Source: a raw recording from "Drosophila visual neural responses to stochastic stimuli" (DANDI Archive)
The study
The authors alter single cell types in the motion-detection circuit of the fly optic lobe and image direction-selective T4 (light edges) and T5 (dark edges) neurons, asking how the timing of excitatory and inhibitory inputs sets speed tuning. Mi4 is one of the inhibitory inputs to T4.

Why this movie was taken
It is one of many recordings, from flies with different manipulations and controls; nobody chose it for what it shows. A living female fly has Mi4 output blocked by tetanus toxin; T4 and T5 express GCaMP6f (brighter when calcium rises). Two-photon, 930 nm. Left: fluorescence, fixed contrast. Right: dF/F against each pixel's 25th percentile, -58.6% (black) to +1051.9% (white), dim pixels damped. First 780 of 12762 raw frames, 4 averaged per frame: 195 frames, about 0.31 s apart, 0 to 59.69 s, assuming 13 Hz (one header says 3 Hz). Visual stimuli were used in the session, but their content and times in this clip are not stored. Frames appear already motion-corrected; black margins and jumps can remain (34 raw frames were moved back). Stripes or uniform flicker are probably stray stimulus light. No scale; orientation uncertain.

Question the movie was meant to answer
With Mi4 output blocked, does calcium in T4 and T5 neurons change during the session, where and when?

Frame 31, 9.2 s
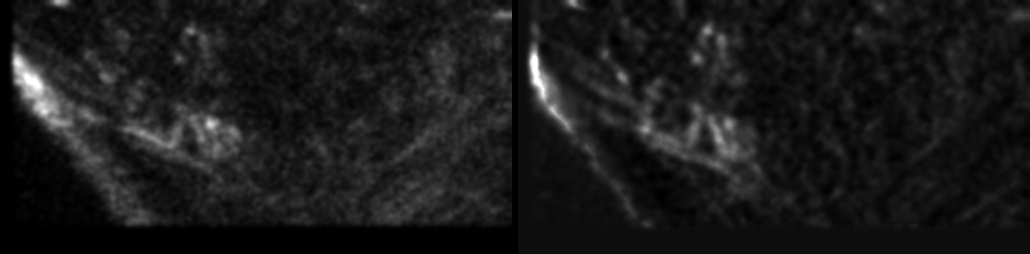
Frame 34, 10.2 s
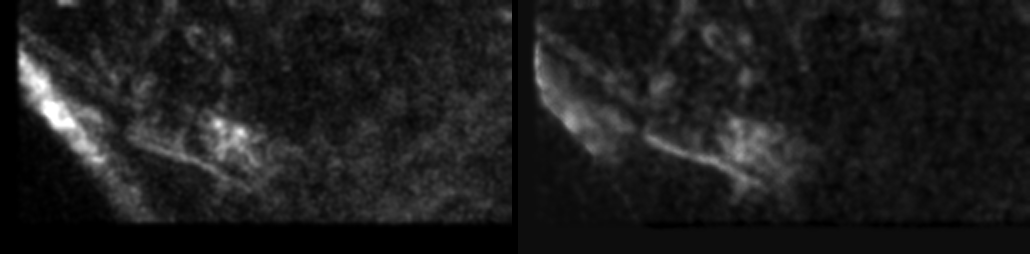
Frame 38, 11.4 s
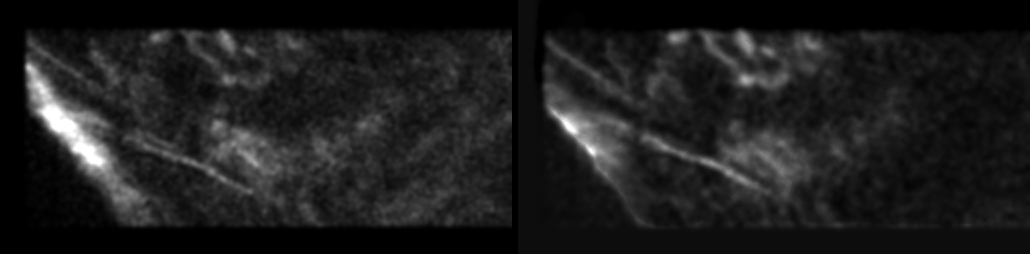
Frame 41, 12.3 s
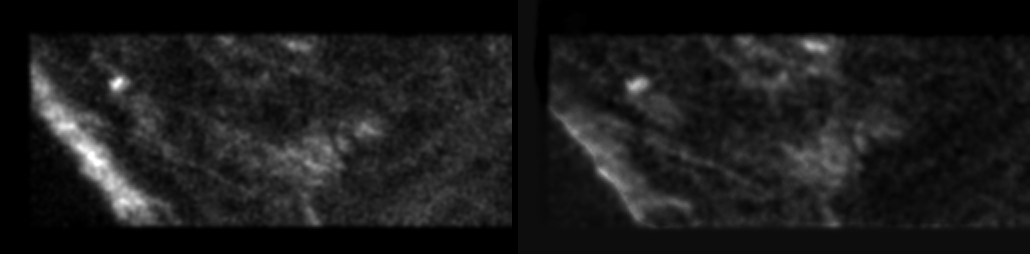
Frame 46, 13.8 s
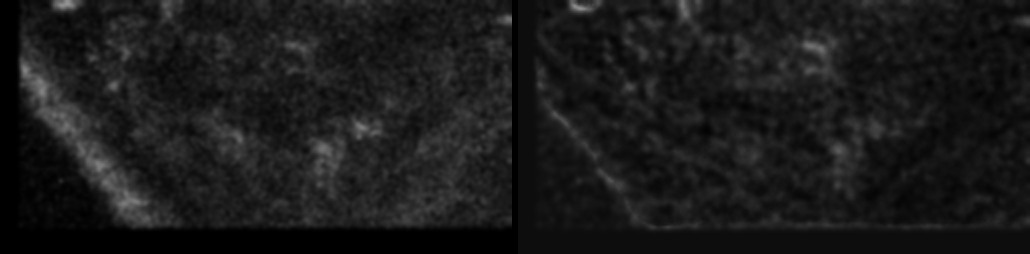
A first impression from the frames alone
Brightening and darkening recruit the band from opposite ends in opposite order, with a neurite half that responds only to brightening. Seen: the three responses during rising stray light (from about 8.9, 33.3 and 57.5 s) start at the band's neurite end and advance. The two during falling light (border end from about 24.6 and 48.3 s) start at the border end, reach the middle and leave the neurite end at rest. The border end therefore joins both kinds of response (strongly in the first), while the neurite end joins only brightening. Known: T4 signals light edges and T5 dark edges. Inference: the two edges may travel in opposite directions, and the neurite half may hold mainly T4 processes in this plane, may lie where T5 is not driven by this direction, or may be suppressed during darkening. If the brightening sweep is T4, those cells stay strongly responsive without Mi4.

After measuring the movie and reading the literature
Moving edges light up a band from either end
In this one fly a strip of motion-sensing nerve endings lit up from one end in all three brightenings of the screen and from the other end in both darkenings, but in three other flies two changes of the same kind swept the cells in opposite orders, so brightening versus darkening does not by itself set the order.

What could not be tested comes first. The stimulus log, the later 94% of the session, T4-only or T5-only flies and the source paper were unavailable. The cause of the pattern in this fly is therefore inferred, not shown.

What is seen. In one Mi4-blocked fly, the oblique band is recruited from its upper end in 3 of 3 brightenings (half-rise 8.95 to 11.61 s; 33.37 to 35.46 s; 57.85 to 58.97 s, the last cut by the clip end) and from its lower end in 2 of 2 darkenings (24.90 and 48.68 s, reaching the middle at 25.45 and 51.85 s). A drift-tolerant measure keeps the order in 5 of 5 events, though an earlier version was weaker for two of them. The reader's silent 'half' is really the top 2-3 of 10 segments: segments 4-5 do respond to darkening. The bottom joins one brightening strongly and the next barely. A whole-band transient at 0.3-0.9 s is unexplained.

Could processing have made it? Four-frame averaging gives 0.31 s steps; the main sweeps last 1.3-3.2 s, so it cannot create them. It does matter in other2, whose first band sweep lasts 0.35 s, about one step; there the inner arbors, moving for over 2 s, carry the claim. Shifted frames with lost margins fall within the main rises, but the order also holds in falls. The dF/F baseline does not order events. Excerpting leaves only five events, and the frame cuts off the lower end.

Does polarity set the order? Not in general. In 3 of 3 other flies where two events of one polarity could be compared, activity ran in opposite directions: arbors in other2 moved x 171 to 405, then 362 to 124 px in two brightenings; other5, a control, y 141 to 23, then 41 to 160; other4 in two darkenings, y 23 to 163, then 141 to 94, the second weak. The main fly shows no such reversal, and no other fly allowed brightening and darkening to be compared.

Best account, about 80%: edges cross a retinotopic map of T4 and T5 cells with known ON/OFF and direction preferences (PMC5582866; PMC5047565). Evidence against a simple reversed-edge version remains: inner arbors in the first darkening move the same way as in brightenings, and the lower end's phase is not mirrored. Stray-light shape gave mixed answers across four movies and is not used. The silent top may be T5 of another preferred direction or absent from the plane; untested. No effect of Mi4 block can be claimed from one fly.

What is left as new is a description of five events in one fly. Interest is low.

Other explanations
1. In this fly, light and dark edges travelled in opposite directions (about 35%; a version of the best account). For: reversed order, 5 of 5 events; fall 2 inner centroid first moves left (396 to 262 px, weak). Against: fall 1 inner centroid moves right (322 to 404 px), as in rises; the border end responds about 3.6 s after rise 1 starts and about 4.6 and 3.8 s after the falls start, not mirrored about a 5-6 s transit (start times 8.0, 20.3, 44.9 s are read off other4 and assumed shared). Needs the stimulus log; not runnable.
2. Silent top: T5 there prefers another direction, few T5 processes in the plane, or off-screen for those edges (about 50% that one of these explains it; compatible with 1). For: 2 of 2 falls silent in segments 1-2. Against: two falls only, directions unknown; whole-band transient at 0.3-0.9 s. Needs dark edges in all directions; not runnable.
3. A polarity-fixed order or darkening suppression of the top (about 5%). For: 5 of 5 events in this fly. Against: reversal within polarity in 3 of 3 other flies; top never goes below about -0.17 in falls, within noise and drift.
4. Effect of Mi4 block (under 5%). The one comparable same-genotype fly (other2) does not keep the order. No matched control exists.
5. Motion, focus or stray-light artefact (under 5%). Order survives the tolerant measure in 5 of 5.

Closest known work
Nearest opened: PMC5582866 (Haag 2017, passages). Same: T4 answer ON, T5 OFF, four direction subtypes each, retinotopic neuropils; lobula-plate layers tested with ON and OFF edges, selectivity about 0.8. Differs: no sequence along the terminal band, no Mi4 block. Left as new: only the description of five events in one fly.
PMC5047565 (2016, passages opened): different directions of motion activate different lobula-plate regions. Differs: gratings, no polarity split, no timing along the band.
PMC13211874 (C2/C3 feedback neurons, passages opened): T4 and T5 terminal responses to ON and OFF stimuli with inputs blocked. Differs: other cells blocked.
PMC7069908 (review of fly motion computation): seen in search only, not opened.

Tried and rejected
Stray-light shape as a read-out of edge direction: looked useful in other4, but a pixel bootstrap over four movies gave mixed results, including against; dropped. Darkest-pixel stray-light estimate: contaminated by activity and frame shifts. One of three main-movie background patches in a check also dips during rise 1, so patch timing is not used as evidence. First drift-tolerant measure: too sensitive to single samples, weaker for rise 3 and fall 2; replaced in a check and still reported. Ordering falls along the band in other2, other4, other5: too weak. other3 and other6: motion too large.

